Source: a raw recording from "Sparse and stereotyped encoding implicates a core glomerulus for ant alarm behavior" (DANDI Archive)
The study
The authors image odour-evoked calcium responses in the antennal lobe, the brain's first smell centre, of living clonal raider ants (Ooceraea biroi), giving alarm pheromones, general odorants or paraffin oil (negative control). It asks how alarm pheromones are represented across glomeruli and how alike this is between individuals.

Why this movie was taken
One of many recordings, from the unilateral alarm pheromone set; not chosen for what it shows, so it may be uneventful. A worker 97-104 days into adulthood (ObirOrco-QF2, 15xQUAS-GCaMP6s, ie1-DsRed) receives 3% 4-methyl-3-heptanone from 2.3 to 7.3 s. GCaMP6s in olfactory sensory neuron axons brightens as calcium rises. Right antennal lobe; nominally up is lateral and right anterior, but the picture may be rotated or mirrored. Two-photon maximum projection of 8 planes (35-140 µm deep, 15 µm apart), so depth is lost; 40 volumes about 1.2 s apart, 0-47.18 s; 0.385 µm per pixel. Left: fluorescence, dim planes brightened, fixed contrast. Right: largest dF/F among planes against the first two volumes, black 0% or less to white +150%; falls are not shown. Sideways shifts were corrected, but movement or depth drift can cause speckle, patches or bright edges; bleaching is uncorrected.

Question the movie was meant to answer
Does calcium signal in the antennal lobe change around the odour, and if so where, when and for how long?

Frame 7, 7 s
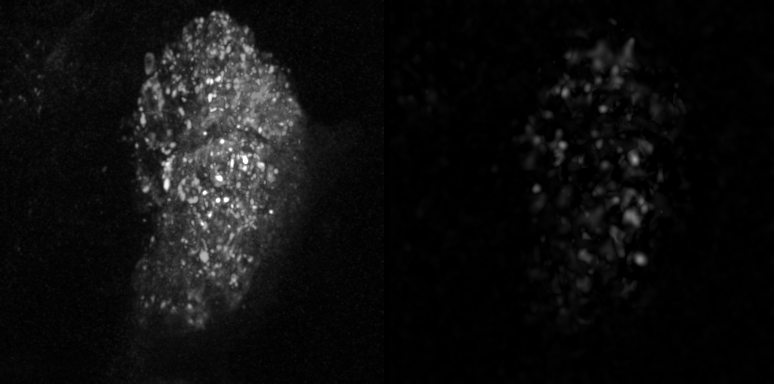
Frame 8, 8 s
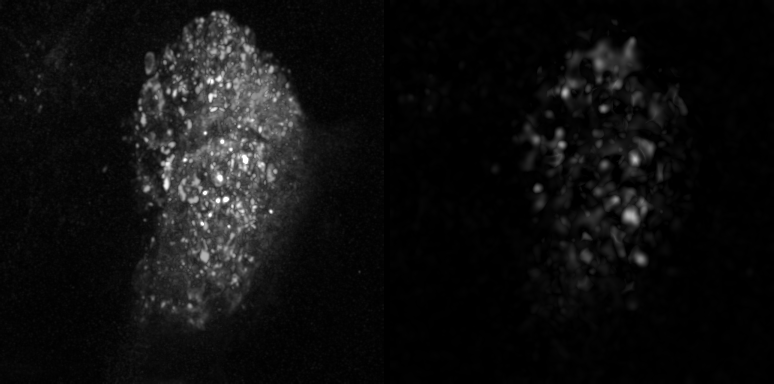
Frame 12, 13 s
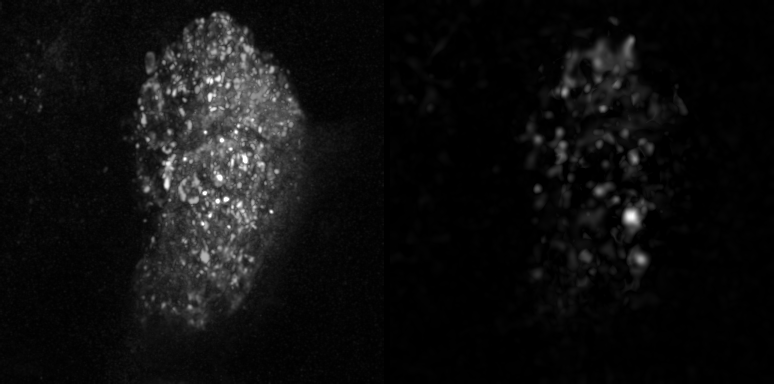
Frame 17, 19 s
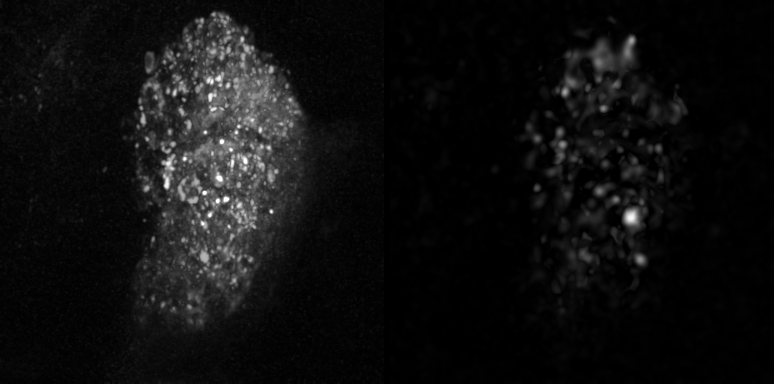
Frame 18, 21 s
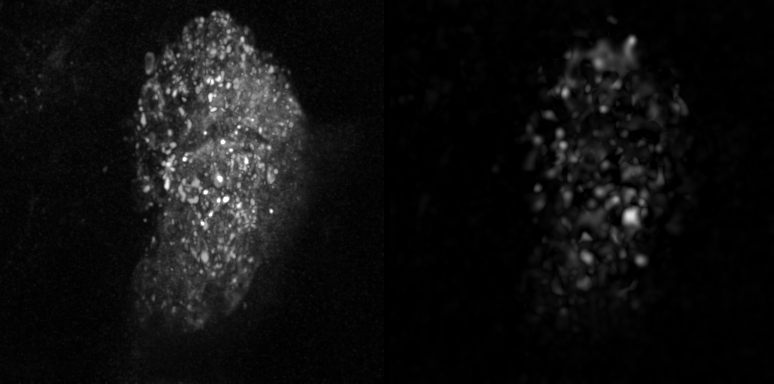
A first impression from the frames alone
One odour-timed territory keeps rising for about 6 s after odour offset and stays raised for tens of seconds. Seen: the territory grows from about 7 s, is near 140% from 13 to 18 s, falls from about 20 s, and remains a compact core at 31-33 s when most other sites are dark. A faint core is still there at 44 s. Established: GCaMP6s normally clears within seconds once firing stops. Inference: its axons kept firing, through lingering pheromone, slow receptor deactivation or reduced presynaptic inhibition. Delivery alone does not easily explain why it outlasts the pair recorded in the same trial.

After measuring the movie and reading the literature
Ant alarm-odour site stays active after odour
In a living ant's smell centre, one small spot that responds to a 5-second puff of alarm pheromone stayed bright for about 25 seconds afterwards, but it outlasted a neighbouring pair of spots in only two of three trials of that ant, and similarly long responses to brief odours are already known from fruit fly smell neurons.

In this ant, one territory that answered a 5 s alarm-pheromone pulse outlasted a co-active pair in 2 of 3 trials, and the third speaks against a fixed property. The tests that would settle the cause (odour at the antenna, spikes, registered single planes, paraffin oil) could not be run.

In the main movie the territory reached a quarter of its rise at 7.3 s, peaked at about 126% at 13.3 s, held to 18 s and fell below half at 29 s. Two corrections follow. First, the tissue moves. At frames 27-28 and 37-38 it returns towards its baseline position and the whole lobe dims, so darkness elsewhere at 31-33 s does not show silence. Yet there the territory still reads about 50% and holds the lobe maximum, and of the 7 responding sites only this one clearly exceeds the other low-motion frames. By plain, motion-affected half-times it ranks 4th of 7, and raw fluorescence is +21% at 31.5 s but only +6% at 32.7 s. At 44 s it is no longer distinctive. Second, the late rise is mostly delivery lag: 6 of 6 measured sites begin about 4 s after nominal onset, and the sister paper takes its peak from frames 9-14.

In the same ant at 48% the site dominates, with tau 15-24 s against 10-16 s for the pair and raw fluorescence still +57% at 31.5 s. In the second 3% trial it peaks at 68%, is below half at 16.9 s and does not outlast the pair (20.6-21.8 s). In another ant at 48% a like-placed site is long but tied with a second site and heavily clipped; two other 3% ants lack a clear counterpart. I expected duration to follow response size, but over 41 sites in six movies it does not (Spearman 0.15, p=0.36).

Could processing have made it? The largest-among-planes dF/F against two baseline volumes can turn depth drift into brightness, and depth is lost. I put that at about 15% for the tail; clipping inflates the 48% half-times.

The cause is untested. Continued firing is not required: in flies, 5 s of odour gives axon-terminal calcium lasting about 40-90 s, partly from internal stores, and prolonged responses occur in some glomeruli. Slow receptors and lingering odour remain open. The source paper was unavailable; a sister-paper caption says alarm-glomerulus time courses from these older ants are plotted. What is left as new is one ant territory and its pheromone. I judge it a probably real, prolonged response: a new case of a known kind.

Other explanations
1) Movement or depth drift makes the plateau or tail. For: frame-to-frame similarity drops at frame 3 in main (0.958 against a median 0.986) and reverses partly at frames 27-28 and 37-38; the site's trace correlates 0.55 with the lobe-wide signal; raw fluorescence at 32.7 s is only +6%. Against: lobe maximum at 31-33 s, in-plane shift 0.4 px or less, recurrence at 48% with strong raw fluorescence. About 15% for the tail; likely contributes to trace shape and to the 44 s core.

2) Delivery lag explains the rise after offset. For: 6 of 6 main-movie sites reach a quarter of their rise at 6.0-7.3 s; the sister paper uses frames 1-5 as baseline and 9-14 (9.7-15.7 s here) as the peak. Against: the pair peaks at 8.5-10.9 s, so this site is still some seconds later; in other movies quarter-rise times spread over 4.8-12.1 s. About 85% as the main cause of the late rise; it does not explain the 31 s tail.

3) Lingering odour with glomeruli of different sensitivity. For: long response at 48%. Against: no general link of size and duration over 41 sites; the pair decays faster in 2 of 3 trials. About 35%, untested.

4) Terminal calcium stores or slow clearance without firing. For: fly precedent. Against: untested in ants. About 30%.

5) Slow receptor deactivation. For: SNMP1-less fly pheromone neurons hardly decline 20 s after a pulse. Against: a mutant; and a fixed property should not change from 29.0 to 16.9 s between two 3% trials. About 20%.

6) Display and processing. Clipping affects the core only in main, but up to 94% of the r=4 px core in the same-ant 48% movie and all of it in the other-ant 48% movie, so their half-times are overestimates. Taking the largest dF/F among planes favours positive excursions. Neither explains a local tail alone.

7) Reduced presynaptic inhibition: no evidence for or against.

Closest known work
Nearest: PMC3226658 (opened, passages): Drosophila olfactory receptor neuron axon terminals; 5 s of odour gives calcium lasting about 40-90 s depending on odour, with a second component from internal stores. Same: compartment, pulse length, tens of seconds. Differs: fly, GFP-aequorin, general odours, lobe region rather than one glomerulus. Left as new: only that this occurs in one ant territory with an alarm pheromone, in 2 of 3 trials longer than a co-active pair.

PMC5960692 (opened, passages): fly receptor axons with GCaMP; glomeruli sorted into on, off and prolonged (27% prolonged), odour- and glomerulus-specific. Same: neighbours differ in decay. Differs: fly, 10 s general odours.

PMC11265976 (opened, passages): same ant line, odour and imaging approach; alarm glomeruli plotted over time; slower PG_b decline to 3-hexanone in old ants. Differs: passages read do not report a tail to this pheromone.

PMC4177743 (opened, passages): SNMP1 needed for fast termination of pheromone firing in flies; mutants stay active beyond 20 s. Differs: mutant, spike recording.

PMC3499765 and PMC11449909 (search hits, not opened): receptor-dependent timing in fly, stimulus-duration coding in moth receptor neurons.

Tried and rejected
Pure motion artefact: made unlikely, not excluded, by low-motion frames. My first wording "position-matched" was too strong: those frames only come nearer to baseline. My first claim that duration follows response size: withdrawn after 41 sites gave Spearman 0.15. Part of the apparent frame-3 loss of similarity is self-inclusion, since frames 1-2 are the baseline; a smaller real step remains between frames 2 and 3. "Every site starts at 6-7 s": narrowed to 6 of 6 in main. Darkness of other sites at 31-33 s as proof that they fell silent: rejected. 44 s core: rejected. Consistently outlasting the pair: rejected by the second 3% trial. Duplicate frames: none in six movies. The site as PG_b: no figure could be compared. A first multi-movie script failed on greyscale frames and was rerun.

